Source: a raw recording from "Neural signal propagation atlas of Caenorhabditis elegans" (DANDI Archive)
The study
The authors activate single head neurons of immobilized, awake C. elegans, image calcium across the head, and compare how activity propagates with the anatomical wiring.

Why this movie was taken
It is one of many recordings made to build the atlas, not chosen for what it shows. Worm 1 is an L4 larva, wild-type background (AML462), with nuclear GCaMP6s (brighter with more calcium) and the light-activated actuator GUR-3/PRDX-2 throughout its neurons. Left: fluorescence; small spots are neuronal nuclei, much larger blobs probably not neurons. Right: dF/F against the first 7 s, orange up, blue down, saturating at ±78%, each frame averaged with the one before. Each frame is a maximum projection of about 25 planes, so depth is lost; 2 volumes/s, 0 to 58.99 s, 119 frames. A ring marks the two-photon aim from 3 s before a pulse, red during it: RMDDR at 7.5–8.0 s (59% from left, 56% from top of each panel), an unidentified neuron at 38.3–38.8 s (47%, 55%). No motion or bleaching correction; movement gives paired orange and blue edges, and a flash only during a pulse can be artefact. Scale not recorded; the view may be rotated or mirrored.

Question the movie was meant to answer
Does calcium change in the targeted neuron or in other neurons after each pulse, and if so where, when and in which direction?

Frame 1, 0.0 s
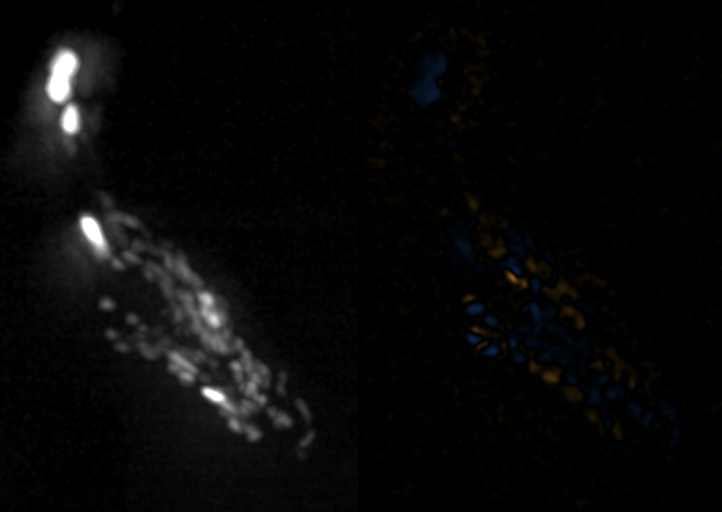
The neurons here are those of the worm's head ganglia, packed around the pharynx and the nerve ring where most of their synapses lie. Because GCaMP6s sits in the nucleus, each small spot reports one cell's calcium, while the neurites and synapses linking the cells stay unseen. Depolarization opens voltage-gated calcium channels, and the nuclear signal follows with some delay. Chemical synapses, gap junctions and extrasynaptic neuropeptides can each pass activity onward, and inhibition could lower calcium in a partner.

The experiment will excite one neuron at a time through GUR-3/PRDX-2, first RMDDR. In other work, RMDs are cholinergic motor neurons that drive head bending and can hold two stable membrane potentials, so an evoked response could outlast the pulse.

No stimulus has been given yet. The nuclei form an elongated field with a sparser gap along part of it, probably pharyngeal tissue. The much larger bright bodies beyond one end are probably coelomocytes carrying a fluorescent marker. Departures from the 7 s baseline are weak, and increases lie directly beside decreases at many nuclei, which suggests slight tissue displacement more than calcium change. Spontaneous activity cannot be excluded from one frame, but no neuron stands out as strongly active relative to its baseline.

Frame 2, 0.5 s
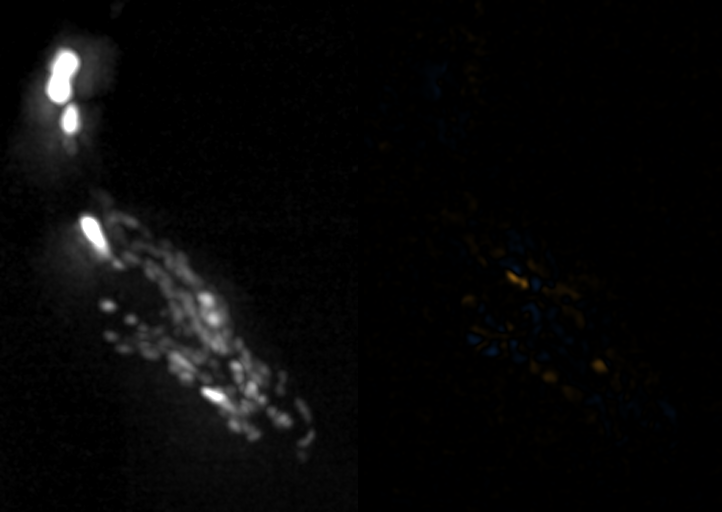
The head neurons stay near their resting calcium levels, and the tissue has probably settled closer to its average position. The weak departures from baseline fade across most of the ganglia and also in the large, probably non-neuronal bodies. Such a shared change fits a small shift in position or focus better than many neurons changing calcium together, although averaging with the previous frame accounts for some of the smoothing.

Two places persist or stand out. Beside the sparser gap, an elongated increase remains with decreases directly next to it, so displacement is still the simpler reading. Farther along the ganglia, away from the large bodies, one compact nucleus now reads slightly above baseline without an obvious matching decrease. This could be a small spontaneous calcium rise, since awake neurons are active without stimulation, but one frame cannot establish it. No pulse has been given, so neither can be an evoked response.

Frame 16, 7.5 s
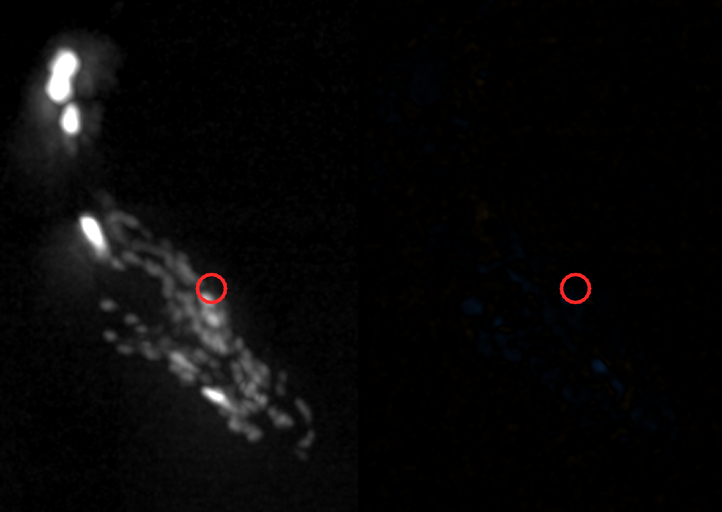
RMDDR is receiving its first pulse, but neither it nor its neighbours show a calcium response yet. The targeted spot, at the ganglion's edge, stays essentially at baseline. That is expected at pulse onset: light must activate GUR-3/PRDX-2, depolarization must open calcium channels, and calcium must then reach the nuclear GCaMP6s. Averaging with the pre-pulse frame would also dilute an early rise.

Two bright nuclei just inward of the target are already dimming, each by about an eighth between the first second and 7.0 s. They may be coming down from activity that preceded the clip. Because that fall lies inside the baseline window, it is easy to overlook, and RMDDR's pulse cannot have started it.

Most other head neurons only flickered around rest. The elongated increase beside the gap did not last, supporting displacement. The compact nucleus farther along, slightly raised early on, fell slightly below baseline by 6.5 s and remains there; an isolated nucleus bordering the gap did much the same. These small declines may be spontaneous calcium falling, though focus changes could contribute, and they must also be discounted when judging later decreases.

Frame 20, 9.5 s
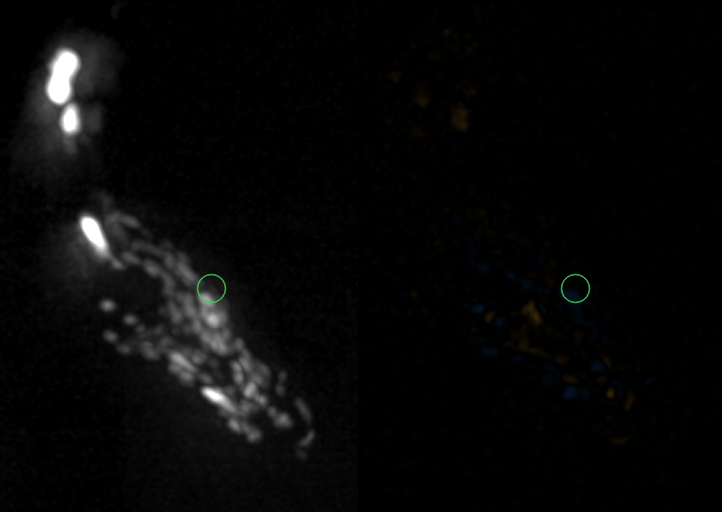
RMDDR shows no calcium rise in the 1.5 s after its pulse ended. The dim tissue in the middle of the targeted spot stays at its baseline level. GUR-3/PRDX-2 may have depolarized it too weakly, the aim may have missed, or nuclear calcium may still be lagging. The slight decrease at the spot's inner margin belongs to the first of the two bright inward nuclei, which simply continues the decline it began before the pulse. The weak, field-wide lift at 8.0 s covered areas without cells and lasted one volume, so it is probably stray light.

One candidate follower appears: deeper in the ganglion, beside the gap, a patch rises by 9.0 s and spreads by 9.5 s. Its timing would allow synaptic or gap-junction transmission. However, it extends along the tissue among decreases, and the large, probably non-neuronal bodies shift from slightly below to partly above baseline, so small displacement explains much of this pattern. Toward the far end, one end of the brightest neuronal spot, level until the pulse, falls by roughly a tenth, too little yet to call inhibition. The compact nucleus already low before the pulse dims less by 9.5 s. Propagation is not yet established.

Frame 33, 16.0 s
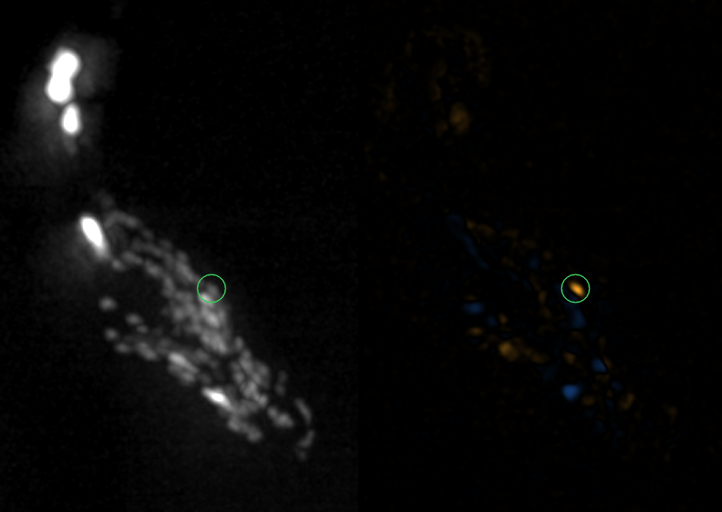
RMDDR, or a nucleus immediately beside it, now gives the strongest increase in the ganglion. A dim, compact nucleus emerges within the targeted spot from about 12 s, climbs through 15.0 s and by 16.0 s is more than twice its earlier brightness. The onset is about 4 s after the pulse ended, so a delayed response is possible, perhaps through slow GUR-3/PRDX-2 signalling or recurrent excitation, but so is spontaneous activity.

Movement explains this poorly, because the nucleus brightens in place in the fluorescence itself as its own peak. The weak decrease flanking it is the bright inward nucleus, now about a quarter below its starting level and falling smoothly since before the pulse.

The candidate follower beside the gap faded by 11.5 s, favouring displacement. Toward the far end, the end of the brightest spot that began to dim at 8–9 s is now nearly a third below baseline. Unlike the neighbouring compact nucleus, which was low before the pulse, it was level until then. It is therefore a candidate for evoked loss of calcium, though one coincidence in time does not establish inhibition.

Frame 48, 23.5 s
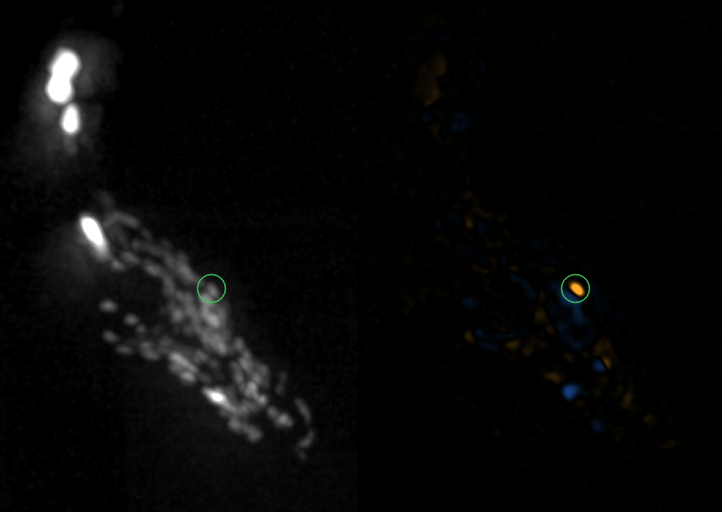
RMDDR, or a nucleus right beside it, holds a high signal 15.5 s after its pulse ended. Its fluorescence reaches roughly three times baseline by about 18 s and then stays there with little sign of decay. If this is calcium, the cell has entered a sustained depolarized state, perhaps the upper of the two stable states described for RMDs in other work [PMC6602206], or prolonged GUR-3/PRDX-2 signalling is driving it. The late onset still leaves a spontaneous switch possible.

Edges elsewhere wander and the large bodies switch sign between frames while this nucleus keeps its place, so movement explains it poorly.

The decrease inward of it comes from the two bright nuclei there. The nearer has lost about two fifths of its starting brightness and the farther about a quarter, while most other nuclei have not dimmed. Calcium is therefore probably falling in these two cells, but they were already falling before the pulse, which argues against RMDDR having started it. One end of the brightest far-end spot also stays low. The isolated nucleus by the gap fluctuates, and the patchy increases across the gap weaken. No follower neuron is convincingly recruited.

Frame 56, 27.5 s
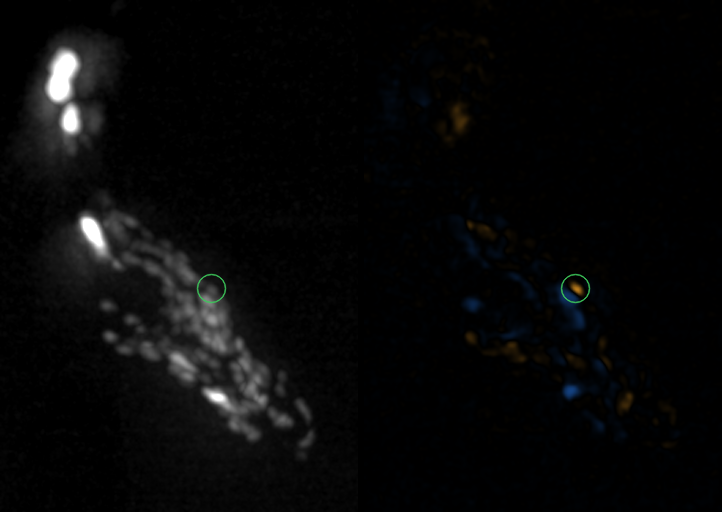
RMDDR, or the nucleus right beside it, is leaving its peak: its fluorescence falls by about a quarter between 23.5 and 25.0 s, then eases only slightly to 27.5 s, when it remains about twice its baseline. If this is calcium, drive has weakened without the cell returning to rest, so the high state was not as fixed as it seemed at 23.5 s. Waning GUR-3/PRDX-2 signalling or partial repolarization could do this, with pumps and buffers clearing calcium.

The large bodies darken at the same moment, so a small change of focus may contribute. However, the ganglion does not slide sideways, the two inward nuclei show no matching jump, and RMDDR does not recover when the large bodies partly brighten by 27.5 s. A real fall in calcium is therefore the better reading.

The two inward nuclei keep declining at the same gradual pace, independently of RMDDR's step. The isolated nucleus bordering the gap dims again from 25.0 s, but it was low before the pulse. No follower is established.

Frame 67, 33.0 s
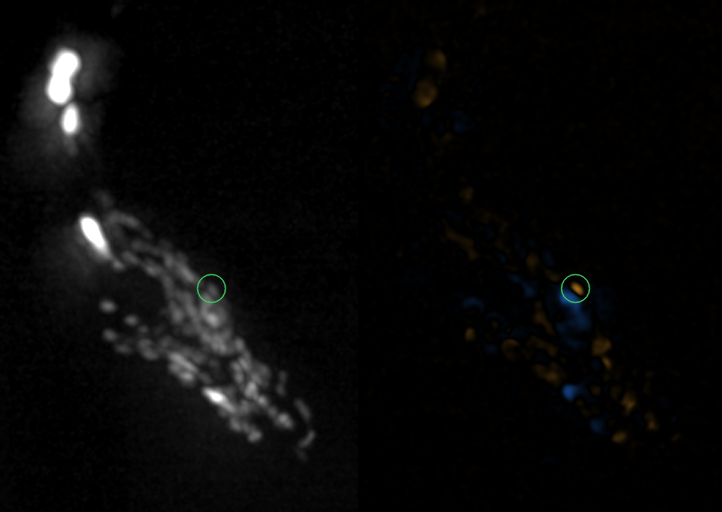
RMDDR, or the nucleus right beside it, has stopped declining and holds a lower but clearly raised level, about twice baseline, from 27.5 to 33.0 s, 25 s after its pulse ended. The fall at 25.0 s was therefore a step down rather than the start of a steady return to rest. If this is calcium, entry and clearance are now balanced, probably by a persistent depolarizing current or lingering GUR-3/PRDX-2 signalling.

The two bright nuclei on its inner side continue their gradual loss, the nearer now below half its starting level, while RMDDR hardly changes. That independence fits separate calcium declines better than sliding tissue. Since they began before the pulse, inhibition by RMDDR is not the simplest cause.

A nucleus just beyond RMDDR, along the ganglion's outer edge toward the large bodies, begins to brighten from about 31 s and is about a sixth above its earlier level by 33.0 s. It could be a very late follower, but so long after the pulse spontaneous activity is at least as likely. The isolated nucleus by the gap drifts back toward baseline, whereas one end of the brightest far-end spot stays low.

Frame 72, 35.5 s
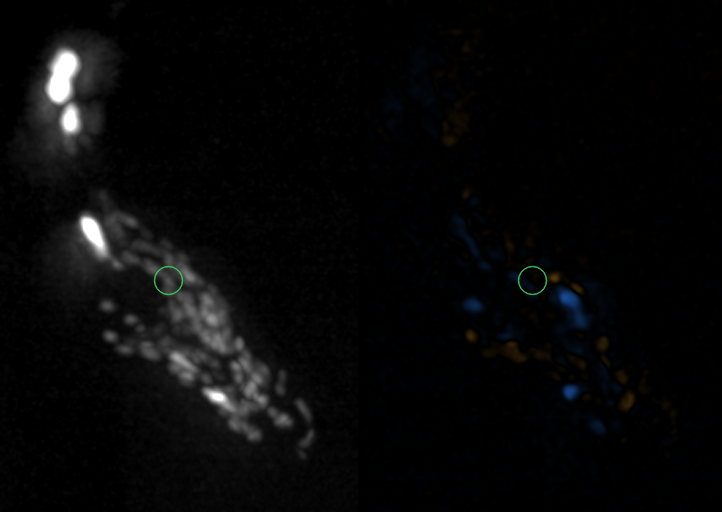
RMDDR, or the nucleus right beside it, loses much of its remaining signal but is not fully back at rest. It stays raised through 33.5 s, falls over 34.0–34.5 s, and a weak signal survives at 35.5 s. The depolarizing drive has probably waned. The head does jolt at 33.5 s and the outer ganglion settles slightly displaced, which may sharpen the fall in the map.

The nucleus just beyond RMDDR rises as RMDDR fades: it is about a third above its earlier level by 34.0 s and holds there to 35.5 s. Because it had begun to brighten before the jolt and does not fade with it, this is probably real calcium entry. It comes some 23–26 s after the first pulse and before the second, so it is more likely spontaneous or slowly recruited than directly evoked.

Several nuclei at the far end of the ganglia brighten at 33.5–34.0 s and fade together, so they are poor evidence of recruited neurons. The isolated nucleus by the gap dims again as the large bodies darken, as it did at 25.0 s, so its dips probably reflect position. The decline in the two inward nuclei continues.

The second, unidentified target sits near baseline before its pulse, a useful reference for any later response.

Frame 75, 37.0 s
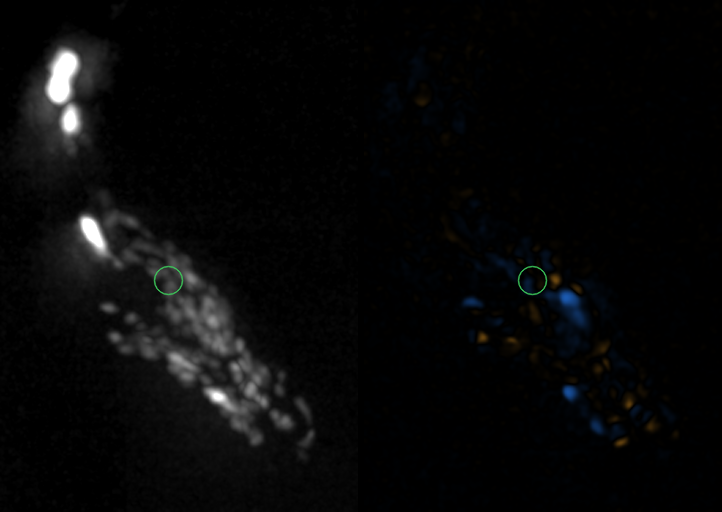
The head neurons show no new calcium event as the second pulse approaches; the head itself moves. The ganglia change little until 36.5 s. At 37.0 s small increases paired with decreases appear together around the second target and among nuclei at the far end, which a muscle twitch or pharyngeal movement could produce.

RMDDR, or the nucleus right beside it, keeps only a thin rim of increase and is near rest. The nucleus between it and the second target stays about a third above its earlier level.

The two nuclei inward of RMDDR keep their place and their low signal through this jolt; the nearer has lost more than half of its starting brightness and the farther more than a third. Most nuclei have not dimmed, so general bleaching does not explain it, and these cells probably have lost calcium. Their decline was under way before the first pulse, which makes inhibition by RMDDR an unlikely trigger.

The second target now has a decrease on one side and a faint increase on the other. Because this precedes its pulse, a similar pattern afterward would not be a response.

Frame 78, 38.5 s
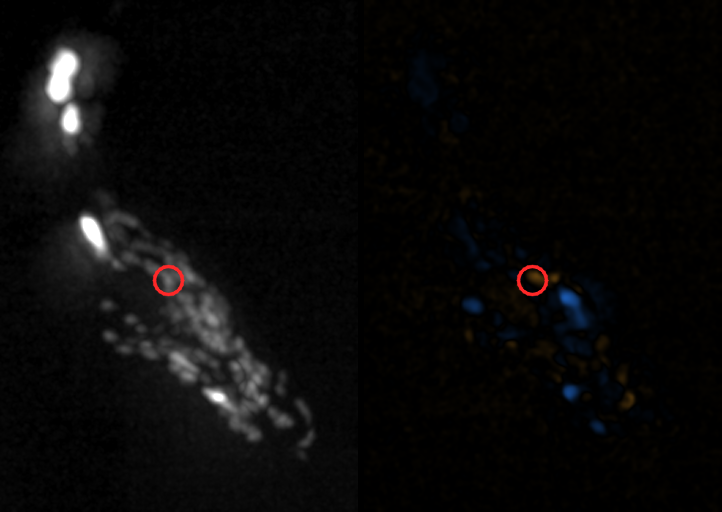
The second target neuron shows its first clear increase, seen during its pulse, but calcium cannot yet be separated from a light artefact. The target is almost flat at 38.0 s, once the paired edges I described there have faded; at 38.5 s a compact increase fills part of the spot, with no comparable decrease beside it. Displacement therefore explains it less well than at 37.0 s.

Depolarization through GUR-3/PRDX-2 may have begun, yet only about 0.2 s has passed since the pulse started, little time for calcium to reach the nucleus. The two-photon beam could also excite GCaMP6s directly, and a weak lift in cell-free areas shows stray light is present. Persistence after the pulse will be the test.

No follower appears: the adjacent nucleus toward RMDDR was already raised, RMDDR keeps only its thin rim, and the inner decrease and dim compact nucleus are unchanged. The far-end increases largely subsided before the pulse, supporting brief movement.

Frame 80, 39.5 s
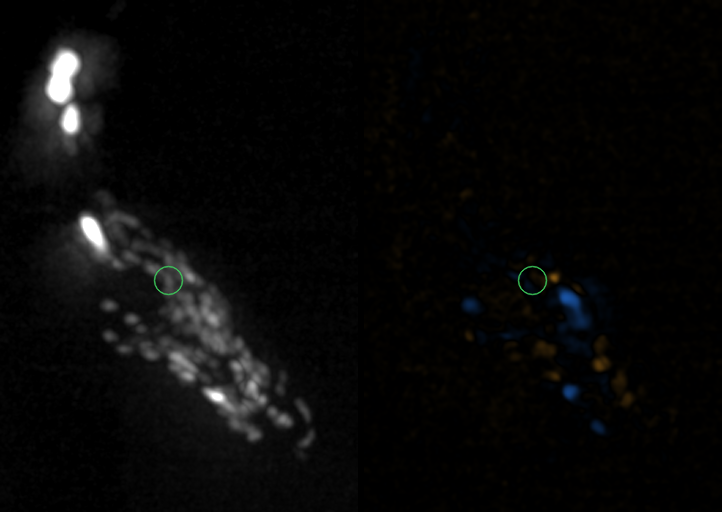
The second target neuron fails the persistence test, so its increase was probably a light artefact and not a calcium transient. The signal is similar at 38.5 and 39.0 s, then nearly vanishes by 39.5 s, just 0.7 s after the pulse. A flash in one volume would last two frames here because of the averaging, and a diffuse lift in the neighbouring gap keeps the same timing. Calcium-bound GCaMP6s normally decays more slowly. GUR-3/PRDX-2 may still be acting, since a slow nuclear response could come later.

The adjacent nucleus toward RMDDR stays raised, but its increase preceded the pulse. Deeper in the ganglia, toward the far end, a few compact patches strengthen by 39.0–39.5 s. These could be early followers, but the large bodies return toward baseline and the isolated nucleus by the gap dims less by 39.5 s, suggesting another small shift. The inner decrease persists, so it is not a product of this pulse.

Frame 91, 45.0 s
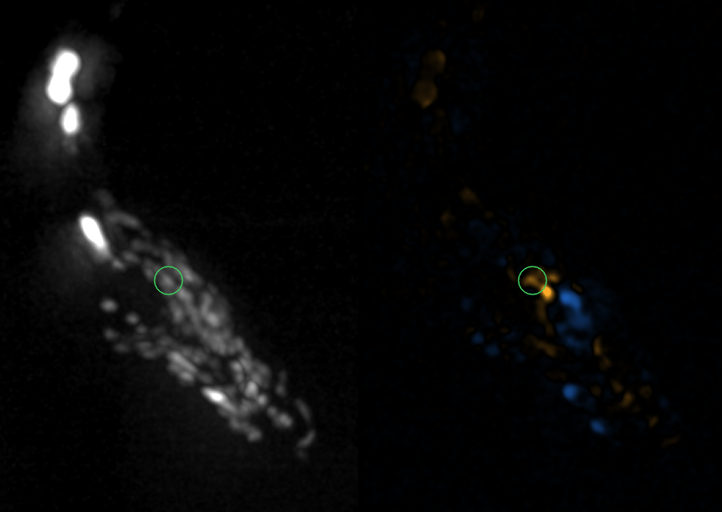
A neuron touching the inner edge of the second target gives the clearest post-pulse response of the movie. Its nucleus is unremarkable at 39.5 s, rises by 40.5 s (about 1.7 s after the pulse), is strong by 41.5 s and stays high to 45.0 s. This compact, sustained increase, with no decrease of similar growth beside it, fits calcium entry better than movement or light artefact. The cell may be a follower driven through synapses or gap junctions, but it is close enough to have been excited directly, or even to be the cell actually hit; a spontaneous event also remains possible.

The targeted spot brightens later and more weakly, from about 43.0 to 45.0 s. This could be delayed GUR-3/PRDX-2 activation or feedback excitation, but a streak strengthening nearby and brightening large bodies at 45.0 s suggest some displacement.

The possible early followers toward the far end break into weak edges by 45.0 s, favouring movement. The inner decrease remains, having preceded this pulse.

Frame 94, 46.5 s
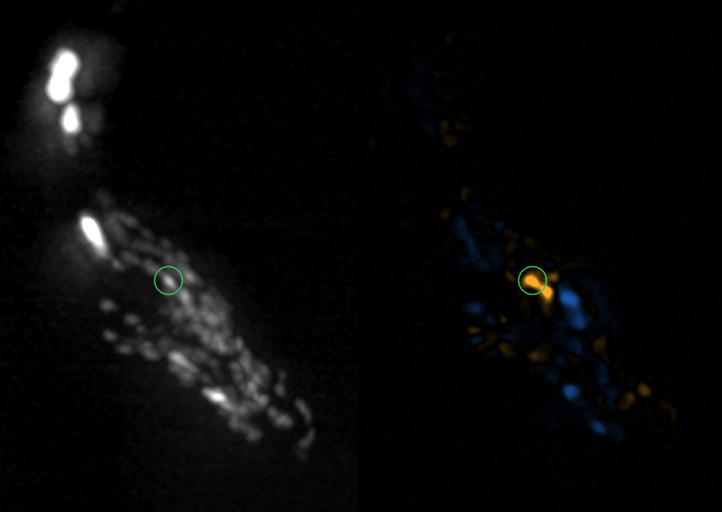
The second target neuron is now probably loading with calcium in earnest. Its weak increase at 45.0 s strengthens in every volume to 46.5 s, about 7.7 s after the pulse, and its nucleus also brightens in the fluorescence itself. Meanwhile the nearby streak fades and the large bodies return toward baseline, so the displacement I suspected at 45.0 s explains little of this rise.

The neighbour touching its inner edge stays high, having risen seconds earlier. That order does not suit a simple target-to-follower relay. The pulse may have excited both cells, with GUR-3/PRDX-2 acting more slowly in the target, or the neighbour may be exciting the target through synapses or gap junctions. RMDDR's candidate response was also late, which fits slow actuator signalling, but a spontaneous rise is not excluded.

A new decrease between the target and the large bodies forms an elongated band flanked by faint increases, suggesting sliding tissue more than inhibition. The older inner decrease persists.

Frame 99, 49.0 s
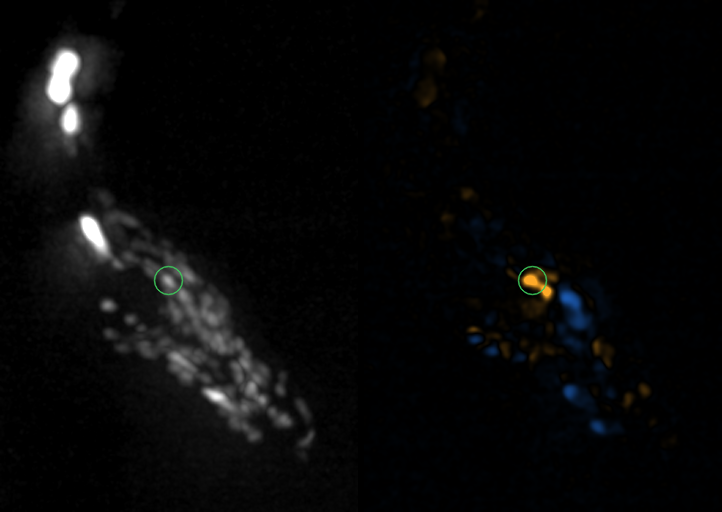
The second target neuron has probably reached a plateau. Its increase grew until 46.5 s but then stays strong, with little net change, to 49.0 s, about 10 s after the pulse. Calcium entry and clearance now seem roughly balanced, so some depolarizing drive, such as lingering GUR-3/PRDX-2 signalling or mutual excitation with the neighbour, probably persists.

The neighbour touching its inner edge also stays high, though its lower tail fades by 48.0 s. With both cells sustained, this interval cannot show which drives the other.

The elongated decrease between the target and the large bodies fades by 47.5–48.0 s while the target holds, supporting my reading of it as sliding tissue. Deeper in the ganglion, one patch strengthens around 47.5–48.0 s and then weakens, too weakly and briefly to count as a follower. A faint diffuse lift in the gap beside the target at 49.0 s has no nuclear outline. The older inner decrease and the dim far-end nuclei persist, so no new inhibition is apparent.

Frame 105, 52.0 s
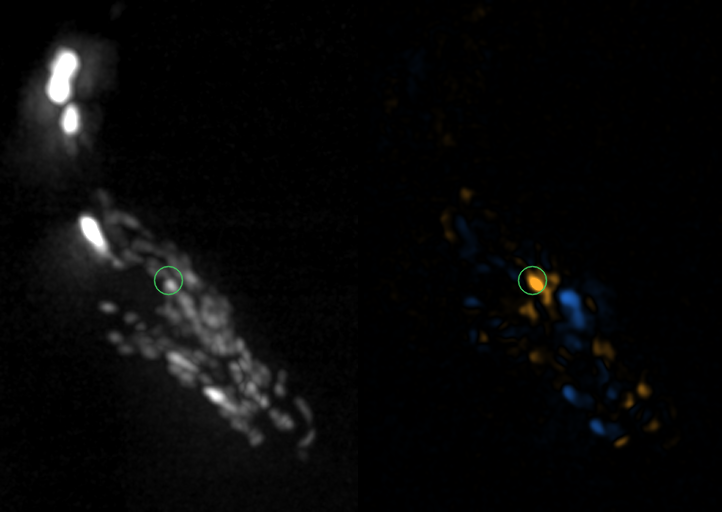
The second target neuron keeps its calcium high while the neighbour touching its inner edge begins to decline, so the two are no longer locked together. The target's nucleus brightens further around 50–51 s, hidden in the map by its ceiling, and stays strong through 52.0 s, about 13 s after the pulse. The neighbour is strong to about 50.0 s, shrinks slightly by 51.5 s, then weakens to a streak at 52.0 s. Calcium clearance may have overtaken entry there, meaning the target probably does not need the neighbour's full activity to stay high; lingering GUR-3/PRDX-2 drive or its own membrane currents could sustain it.

The last drop is less secure, because at 52.0 s the target's bright nucleus shifts inward and paired edges multiply across the ganglia. The new far-end increases are weak evidence for followers for the same reason. The patch by the gap is different: its faint nucleus had begun to brighten by about 50 s, before this jolt, so calcium may be rising there, with movement exaggerating it at 52.0 s. The two inward nuclei and the dim far-end nuclei stay low, with no new inhibition evident.

